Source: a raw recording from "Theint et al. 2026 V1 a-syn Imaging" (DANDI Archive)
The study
Lewy body dementias involve alpha-synuclein aggregates in cortical neurons and impaired visual perception. The authors inject primary visual cortex (V1) of Thy1-jRGECO1a mice with alpha-synuclein pre-formed fibrils, which seed aggregates, or a control solution, and image the awake mice through a cranial window over the following months.

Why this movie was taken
It is one of many recordings of spontaneous or visually evoked activity, and was not chosen for what it shows. Mouse 408, awake and head-fixed, 5 months after injection (fibrils or control not stated), V1 about 200 µm deep. Two-photon imaging of jRGECO1a, a red calcium indicator that brightens when neurons and their processes fire; aggregates are not reported. Left: fluorescence, fixed contrast. Right: dF/F of the same field against each pixel's 30th percentile, 0% black to +60% white, smoothed; faint flickering grain is photon noise. By protocol, gratings in one of 8 directions drift for 1 s, with 3 s of gray screen between; onsets and directions are not in the file. 150 frames, 0.4 s apart (4 raw frames averaged), 0 to 59.6 s, an excerpt of a longer recording; 1.1 µm per pixel. Frames rigidly aligned; depth motion and bleaching uncorrected.

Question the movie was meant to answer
What activity do V1 neurons show during grating presentation, and does it differ with alpha-synuclein pathology?

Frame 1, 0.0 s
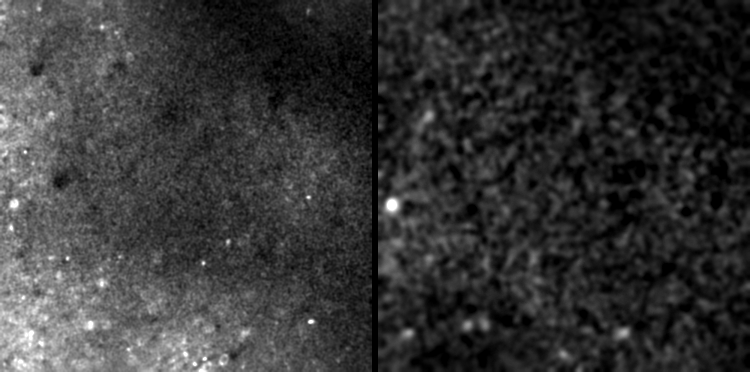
This is layer 2/3 of mouse V1, judging by the depth, where pyramidal neurons combine visual input with recurrent cortical and feedback signals. When a neuron spikes, voltage-gated channels let calcium into its soma and processes, and jRGECO1a brightens; the signal rises quickly but decays over hundreds of milliseconds, so each 0.4 s frame blends nearby spikes. In healthy mouse V1, many of these cells prefer particular grating directions, and firing is sparse and modulated by running and arousal. Fibril-seeded alpha-synuclein aggregates could disturb this by impairing synapses or excitability, but this animal's treatment is unknown and aggregates are not visible.

At this moment the network is mostly quiet, with one strongly active neuron: a compact, soma-sized spot exceeds its own baseline by about 60% or more, while a few other spots rise weakly and the surrounding neuropil stays near baseline. The active cell is probably in or just after a burst, though whether a grating drove it cannot be told. Many small puncta bright in raw fluorescence show no matching rise; they may be indicator accumulated in lysosomes or autofluorescent lipofuscin. The dark round gaps are probably vessels, and the dimmer region may lie beneath one, making activity there harder to detect.

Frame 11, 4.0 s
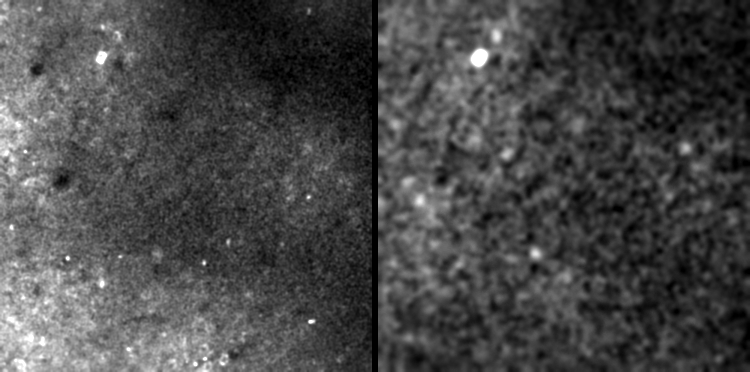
The network alternates between a shared, low-level rise in activity and a quieter state, with different neurons firing strongly each time. The cell active at the start loses its signal over about 1.2 s, in keeping with a burst that ended and calcium being cleared. Neuropil brightens diffusely and peaks near 1.2 s, when a lower-left and a left-side soma approach +60%; other single somata take over at 1.6 and 2.0 s as it fades. From 2.4 to 3.2 s the neuropil is low and only a few scattered cells are weakly active. At 3.6 s a previously quiet upper-left neuron begins to rise, and by 4.0 s it exceeds +60% as the neuropil jumps across the field, most clearly on the left; a neighbour and several scattered cells rise weakly.

Neuropil signal pools many axons and dendrites, so its rise probably reflects common synaptic input. The 2.8 s between the two peaks is shorter than the 4 s stimulus cycle, and two rises cannot separate gratings from running, arousal or slight depth motion. Different strong responders would fit sparse, direction-selective coding, but also spontaneous firing.

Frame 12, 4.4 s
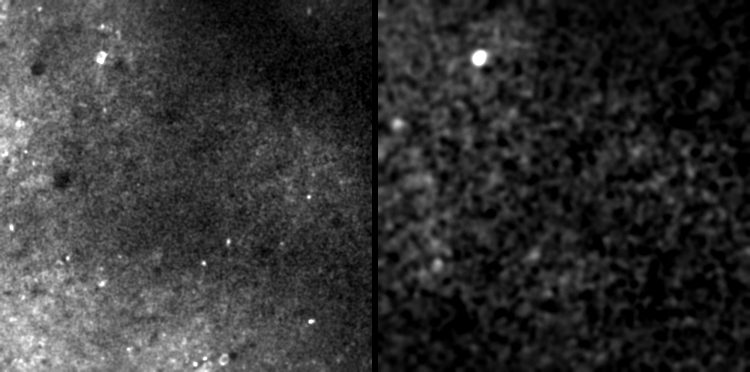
The shared rise ends within one frame while one neuron stays strongly active, so its calcium signal outlasts that of the surrounding network. The neuropil falls back toward baseline across nearly the whole field, staying slightly raised only on the left, and the neighbour and scattered cells that rose at 4.0 s fade or disappear. The strong cell still exceeds +60%; because the display saturates there, continued spiking cannot be told from slow clearance of a large calcium load.

Two other spots on the left, one near the edge and one lower down, are now modestly raised, perhaps neurons firing slightly later, though one frame cannot establish a sequence.

The fast neuropil fall probably reflects the end of a brief common input, as jRGECO1a can decay substantially in 0.4 s. However, some puncta and a ring-shaped structure also change in sharpness, so a small depth shift may contribute. Grating timing remains unknown, so this is not yet an identifiable visual response.

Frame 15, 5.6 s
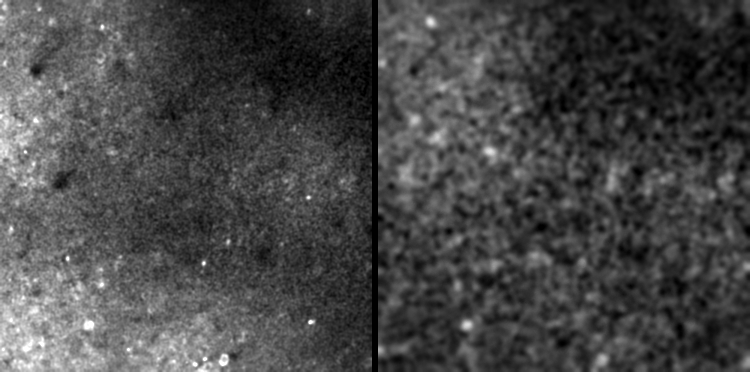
The network moves into another shared rise while the strongly active neuron falls silent. That neuron's calcium signal drops by about 40% by 4.8 s, barely falls further by 5.2 s, then collapses toward baseline by 5.6 s. In V1 of Thy1-jRGECO1a mice the signal halves within about 0.1–0.2 s after a response (PMC6181368), so the pause probably reflects continued or late spiking more than slow clearance. As it dims, its indicator looks ring-like, as expected of a soma whose nucleus holds less jRGECO1a.

The neuropil, quiet at 4.8 s, begins to rise on the left at 5.2 s and is raised across much of the field by 5.6 s. Several different cells now rise modestly, including a lower-left soma that also brightens in raw fluorescence; the ring-shaped structure near the bottom edge had begun rising at 5.2 s.

A rise only about 1.6 s after the last does not fit one rise per stimulus cycle. Separate onset and offset responses or an arousal change could explain it, but the vessel-like gaps also change shape, so brain movement may contribute.

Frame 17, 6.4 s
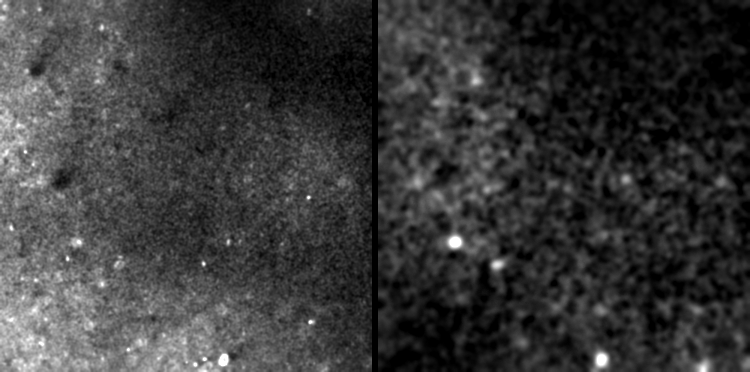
Activity shifts from the diffuse shared rise to strong firing in a few neurons. The neuropil signal declines across most of the field from 6.0 s, staying raised mainly at upper left. Two lower-left neurons about 50 µm apart, both weakly raised at 5.6–6.0 s, jump together at 6.4 s: one exceeds +60% and its neighbour below and to the right nearly does, as spikes probably accumulate into bursts. The ring-shaped structure at the bottom edge also brightens strongly, supporting its identity as a responsive soma, and a cell on the bottom edge further right joins; the lower-left soma active at 5.6–6.0 s fades.

The bottom soma's dim centre fills in, perhaps through nuclear calcium signal, out-of-focus cytoplasm or display saturation. The vessel-like gaps look similar at 5.6 and 6.4 s, which makes a depth shift less likely as the sole cause.

Strong firing after the neuropil peak could reflect recurrent integration or a separate input; without grating times, neither can be assigned to a visual response.

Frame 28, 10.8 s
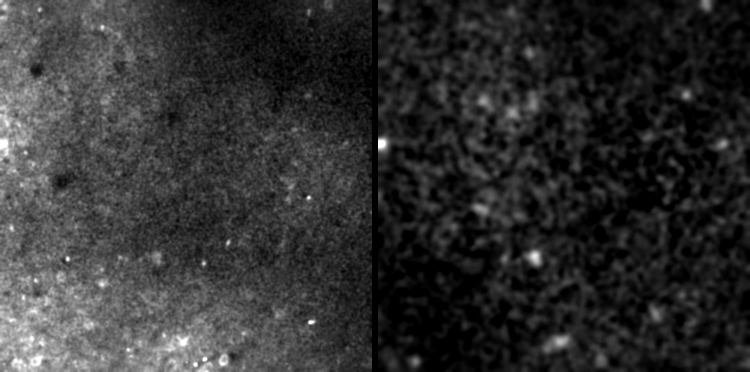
The network passes through one long shared rise, falls nearly silent, then reactivates abruptly. By 7.2 s the neuropil is raised across most of the field and the lower-left pair and ring-shaped soma active at 6.4 s are near baseline, replaced by two neighbouring upper-left somata and a top-edge cell; a right-side soma fires strongly at 7.6–8.0 s. The neuropil stays raised to about 8.4 s, one lower-central soma bursts at 8.8 s, and by 10.0 s hardly any soma is active.

At 10.4 s neuropil jumps across the whole field within one frame as a left-edge soma exceeds +60% together with several lower and corner cells. The neuropil is low again by 10.8 s, while the left-edge soma and a lower-central cell remain active. Their firing thus began with or just after a shared rise and outlived it, as at 4.0–5.2 s.

The 5.2–9.2 s run of raised activity outlasts a 1 s grating, so arousal or running probably contributes, though overlapping visual responses or slight depth motion remain possible. The volley at 10.4 s comes 4.0 s after the one at 6.4 s, which fits the stimulus cycle without proving it.

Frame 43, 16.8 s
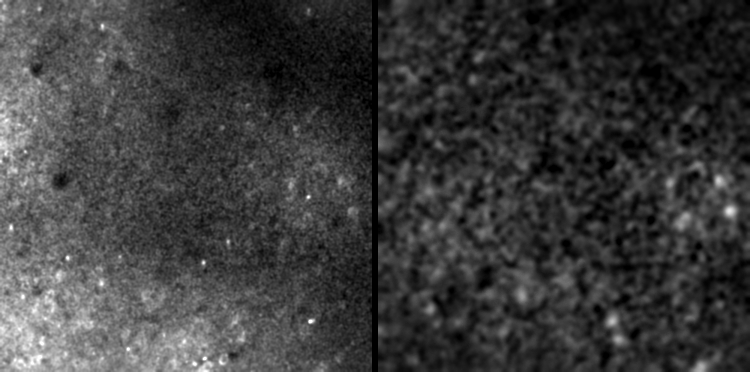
The network runs through several smaller shared rises, each engaging a different set of neurons, with sparse firing between them. The left-edge soma active since 10.4 s fades only after 11.6 s, and a lower-left soma fires strongly at 11.2–11.6 s. At 12.8 s the neuropil rises, mainly on the left, as a lower-left group and a bottom soma fire; all are near baseline by 13.6 s. At 14.4 s the neuropil rises slightly and an upper-left soma, briefly active at 10.4 s, starts a burst that peaks at 14.8 s. A left-side neuron fires strongly at 16.4 s.

By 16.8 s the neuropil rises across much of the field, and several somata on the right become active with two near the bottom; one of the right-side cells also fired at 7.6–8.0 s. This change of ensemble could reflect different direction preferences or a different internal state. The 12.8 and 16.8 s rises are one stimulus cycle apart, but the 14.4 s rise falls between them, so neuropil timing alone does not identify the gratings. The bottom ring-shaped soma looks less sharp, so a depth shift may add to the diffuse rise.

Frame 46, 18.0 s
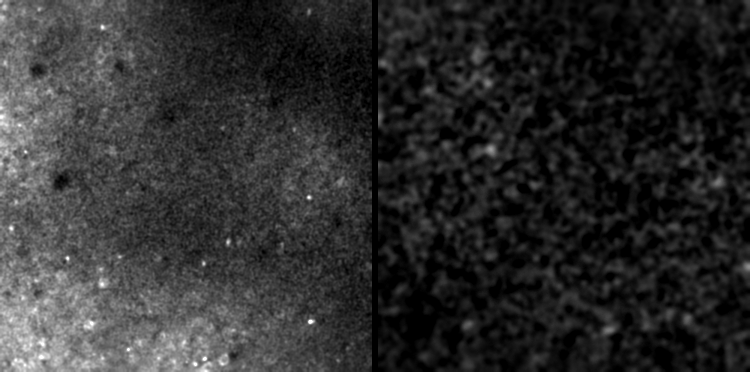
The shared activity subsides over about 1.2 s and the network returns to sparse, low-level firing. Between 16.8 and 17.2 s the right-side and bottom somata lose most of their signal, while the neuropil falls in steps and settles near baseline only by 18.0 s. The somatic signals disappear faster than the roughly 1 s tail of the strong cell at 4.0–5.2 s, probably because these cells fired fewer spikes and stopped sooner.

As that ensemble fades, the same upper-left neuron that dominated at 4.0 s fires again at 17.2 s, visible in both raw fluorescence and dF/F but only about half as strongly, then declines sharply by 17.6 s, consistent with a brief burst. A mid-left spot is modestly raised at 17.6 and 18.0 s, while a lower-left soma rises weakly at 17.6 s and is fading by 18.0 s. Firing in separate cells thus continues as the common input wanes, perhaps from local recurrent drive. A central punctum also dims, so a depth shift may add to the loss; a grating offset cannot be identified.

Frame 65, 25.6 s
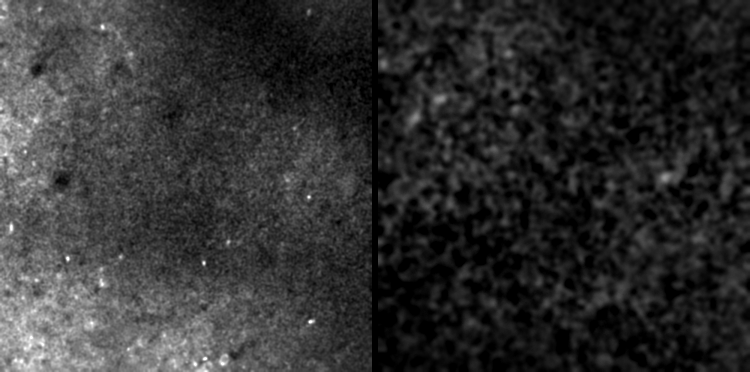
Activity passes through rapidly changing ensembles during two shared rises, falls to a deep lull, then restarts. At 19.2 s two bottom somata fire strongly with several weaker neighbours; both appear as rings in raw fluorescence, as expected of cytoplasmic calcium signal around an indicator-poor nucleus. At 19.6 s the neuropil rises across the field, almost as much as at 16.8 s, while a lower-right soma exceeds +60% and an upper-left soma fires. By 20.4 s the bottom somata are near baseline and a left-edge soma exceeds +60% with a right-side cell and several left-side cells; a second neuropil rise follows at 20.8 s. The ensemble thus turns over within about 1 s around broad input.

Somatic firing largely stops by 21.6 s, and at 23.2 s neuropil is at its lowest of this interval, probably because shared synaptic drive is withdrawn, although the lower-right soma fires again at 22.8 s on the way down. At 24.4 s the upper-left soma of 14.8 s and a lower-left soma fire, and at 24.8 s neuropil rises with a bottom-edge cell. By 25.6 s the lower-left cell is silent and only a few weak cells remain.

The neuropil peaks at 19.6, 20.8 and 24.8 s do not form one 4 s series with 16.8 s, so visual drive remains unproven.

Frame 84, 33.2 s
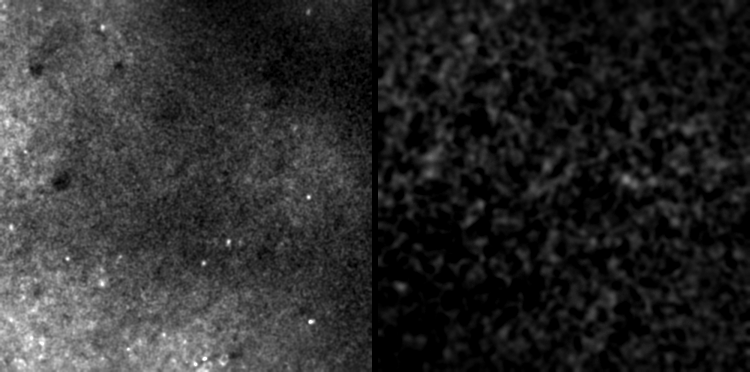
V1 falls into a lull, then re-engages through small, changing groups of neurons and two broad rises. Neuropil drops across the whole field from 26.4 to 27.6 s, deeper than the 23.2 s lull, yet two bottom somata and an upper-left pair are modestly active at 26.8 s. The left-edge neuron that dominated at 0 s switches on at 27.2 s, within that lull, and stays active for about 2 s, exceeding +60% at 28.0 s as two left-side neighbours and an upper-central cell briefly join it. Neuropil rises broadly at 28.8 s as this group fades. At 29.6 s a ring-shaped upper-left soma and a cell beside a lower-right punctum are raised. By 30.8 s one of the upper-left pair exceeds +60%; its partner, the neuron that dominated at 4.0 s, is only weakly active. A second broad rise at 32.8 s recruits no strong soma and is over by 33.2 s.

A neuron firing for 2 s through a lull can evidently be driven without strong shared input, while the 32.8 s rise shows the converse. The pair's weak, unequal activity gives little evidence of coupling. A slight depth shift could exaggerate the uniform neuropil drop.

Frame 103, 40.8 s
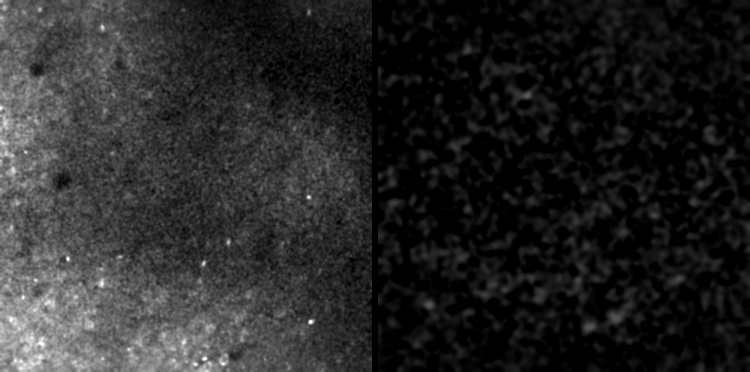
V1 passes through two broad shared rises, each followed within about a second by an ensemble that has fired before. At 34.4 s the neuropil rises broadly with a mid-left soma, and at 34.8 s, as it falls, that soma, its neighbour and the upper-central cell fire together, the same three that joined in at 28.0 s, with new cells along the left edge. By 35.6 s mainly a left-edge soma remains, and at 36.8 s field-wide signal is low.

Neuropil rises again at 37.6 s and an upper-left soma fires at 38.0 s. At 38.4 s three lower-left neurons, spread over roughly 130 µm, brighten strongly together. Two of them are the pair that fired together at 6.4 s, and these peak at 38.8 s; the third, silent at 6.4 s, has already faded. All are near baseline by 39.6 s, field-wide signal dips lowest at 40.4 s, and only weak spots remain at 40.8 s.

The pair returns after about 32 s, eight stimulus cycles, as expected if one grating direction drives both. The other group returns after 6.8 s, not a whole number of cycles, which suits recurrent or state-driven recruitment; neurons with similar responses are preferentially connected in mouse V1 (PMC11981947). Without grating directions, neither can be confirmed.

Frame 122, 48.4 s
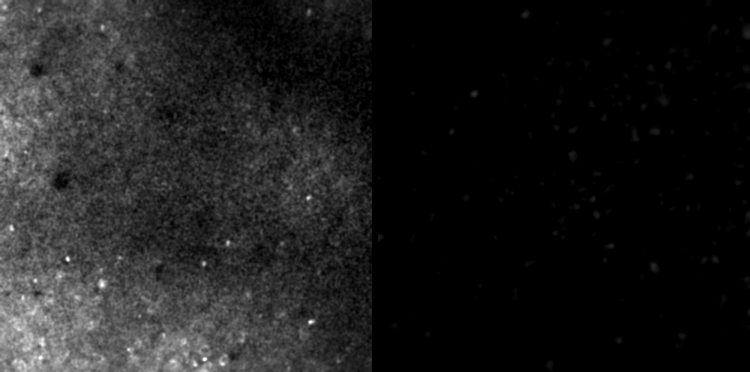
V1 passes through two more shared rises with largely different ensembles, then falls to its lowest level yet. After a quiet 42.0–42.8 s, neuropil rises across the field at 43.2 s as a left-edge soma, a central row of three and two lower-left cells fire; one lower-left cell stays active at 43.6 s with two cells above it. At 44.4 s, with neuropil low, an upper-left soma last active at 19.6 s begins a burst that lasts to 45.2 s. At 46.4 s a soma on the right fires, and neuropil rises at 46.8 s; by 47.2 s it is raised mainly on the left, with several new somata, the strongest at the lower-left edge. As it fades at 48.0 s, the lower-right soma that burst at 19.6–20.0 s fires again with a bottom-edge cell, about 28 s later.

By 48.4 s neuropil and somata are silent, as expected if common drive is withdrawn. The inactive puncta have also dimmed by several per cent since the start, so bleaching or slow focus drift probably accounts for part of the extra depth.

The neuropil rises at 34.4, 37.6, 43.2 and 46.8 s are 3.2 to 5.6 s apart, too irregular to show visual drive by themselves. Individual cells returning after long pauses could reflect a repeated grating direction or internal ensembles.

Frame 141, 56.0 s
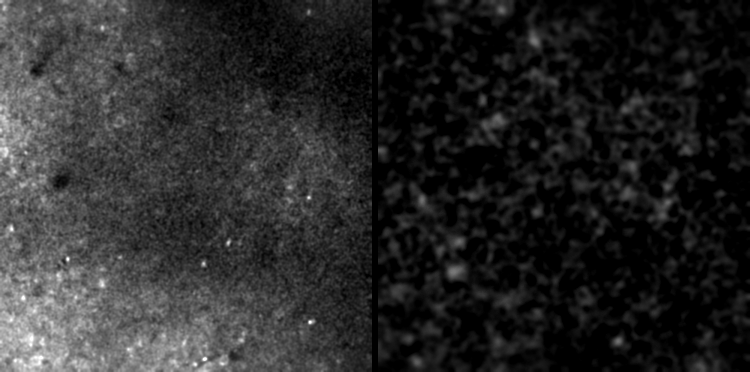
V1 recovers weakly, sinks to its lowest level so far, then enters longer shared activity with only modest somatic responses. Neuropil is slightly raised at 49.2–49.6 s and falls to its lowest at 51.2 s, when almost no soma is active. It recovers partly by 52.0 s, mainly on the left, rises broadly at 52.8–53.2 s, drops at 53.6 s, and stays raised from 54.4 to 56.0 s. A left-side and a bottom soma are active at 50.8 s, an upper-left soma at 51.6 s and another at 53.6–54.0 s, so individual cells again fire without broad drive.

During the last rise, neuropil increases through the centre and right with several lower-left and bottom somata at 54.4–54.8 s, and a top-edge cell fires at 55.2 s. By 56.0 s most of these have faded although the neuropil has not, leaving two neighbouring lower-left spots weakly raised. The prolonged neuropil signal with little local firing could come from incoming or feedback axons and subthreshold dendritic input, or partly from a slight depth shift.

Rises at 49.6, 52.8 and 55.2 s are closer together than the stimulus cycle, so a mixture of visual and internal drive is likely.

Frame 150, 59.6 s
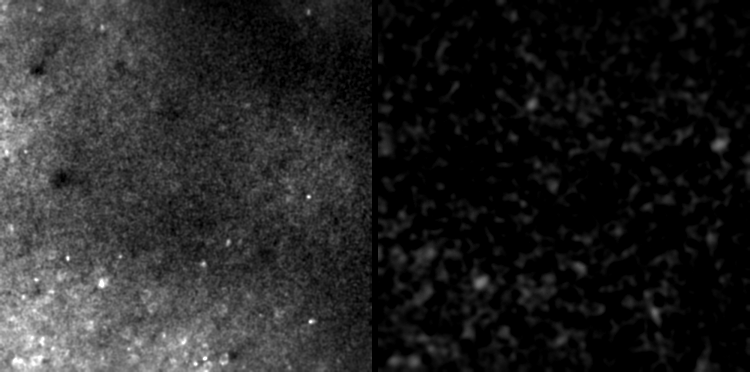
V1 climbs from near-silence into one more shared rise that re-engages a known ensemble, then hands activity to another. At 56.8 s neuropil is at baseline and only a bottom-left soma is active. At 57.6 s the ring-shaped bottom soma that burst at 6.4 s fires strongly again, before the field-wide rise.

At 58.4 s neuropil is raised broadly as two lower-left neurons exceed +60%, with a left-edge and an upper-left cell. They are the same pair that fired together at 6.4 and 38.4–38.8 s. At 58.8 s the top-edge cell exceeds +60%; it also fired at 7.2 and 38.8 s, each time within about a second of the pair. By 59.2 s the pair has faded and a different set of bottom somata rises, several as rings in raw fluorescence, perhaps cells with another tuning or recruited recurrently. By 59.6 s most have faded; a right-side cell persists and a bright lower-left structure rises.

The pair's three joint events are about 32 and 20 s apart, close to eight and five stimulus cycles, as expected if both prefer a grating direction that returns in a varied order. The direction is not recorded, so this is a strong hint rather than proof, and treatment identity and any pathology effect remain unknown.

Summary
Layer 2/3 neurons in V1 combine visual, recurrent and state-dependent input. Their spikes admit calcium, which jRGECO1a reports in somata, while the neuropil signal pools many axons and dendrites. Here the network alternated between brief shared neuropil rises and quieter periods, with small, changing groups of neurons firing. One neuron dominated at 0 s and again at 27.2–29.2 s; another fired strongly at 4.0–5.2 s and more weakly at 17.2 s. Shared activity was nearly continuous from 5.2 to 9.2 s, then came in shorter rises, the clearest at 10.4, 12.8, 16.8, 19.6, 28.8, 32.8, 34.4, 37.6, 43.2, 52.8, 55.2 and 58.4 s. Some rises brought volleys of somata (10.4 s); others recruited few (32.8 s). A pair of lower-left neurons fired together at 6.4, 38.4–38.8 and 58.4 s. Lulls fell at 23.2, 26.4–27.6, 48.4 and 51.2 s. They probably reflect withdrawn common input, but fluorescence fell about 13% over the minute and inactive puncta lost about 10%, so bleaching or slow focus drift explains much of their progressive deepening.

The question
The movie answers this partly. It shows sparse bursts in changing groups of neurons and intermittent shared rises. Somatic firing follows the 4 s stimulus cycle: active somata are about 2.8 times more frequent at one phase (6.4, 10.4, 14.4, 34.4, 38.4 and 58.4 s fall near it) than at the quietest. So regular a pattern would rarely arise by chance, and two black-screen recordings, one from this mouse, do not show it. Visual drive is therefore likely for part of the firing. The neuropil rises are not clearly locked to 4 s here, although they are in three other grating recordings, including this mouse at 63 µm. Tuning cannot be identified without grating onsets and directions. Whether activity differs with alpha-synuclein pathology is not answered: this is one animal of unstated treatment, without a matched comparison or an aggregate signal. In somatosensory cortex, fibril seeding raised activity and pairwise correlations nine months after striatal injection (PMC8643497), which suggests what to compare.

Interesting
1. The same two neurons, about 50 µm apart, fired together at 6.4, 38.4–38.8 and 58.4 s, roughly eight and five stimulus cycles apart, and a top-edge cell followed within about a second. A different trio fired together at 28.0 and 34.8 s, which is not a whole number of cycles. The pair could share direction tuning; the trio suits recurrent coupling or internal state. Confidence that they recur is high, and that the cause is tuning is moderate. Test by aligning somatic traces to the logged grating direction and comparing with black-screen periods.

2. Somatic firing keeps the 4 s rhythm while neuropil does not, although neuropil usually responds to gratings more reliably than somata in V1 (PMC5519560). Arousal, running or depth motion may add fluctuations that mask it. Inactive puncta barely follow the fast neuropil changes, so these are not simply changes in illumination. Confidence is moderate. Test with running and pupil records, and a calcium-independent reference channel.

3. Many bright puncta persist without matching dF/F rises, including the one at right centre. jRGECO1a puncta colocalise with the lysosomal marker LAMP-1 in V1 (PMC4846379), and accumulation also occurs in Thy1-jRGECO1a mice (PMC6181368), so trapped indicator is likely; lipofuscin is a guess. Confidence that they are mostly inactive is high, and in their identity moderate. Test with spectral imaging, and histology for LAMP1 and phosphorylated alpha-synuclein in fibril-injected and control mice.

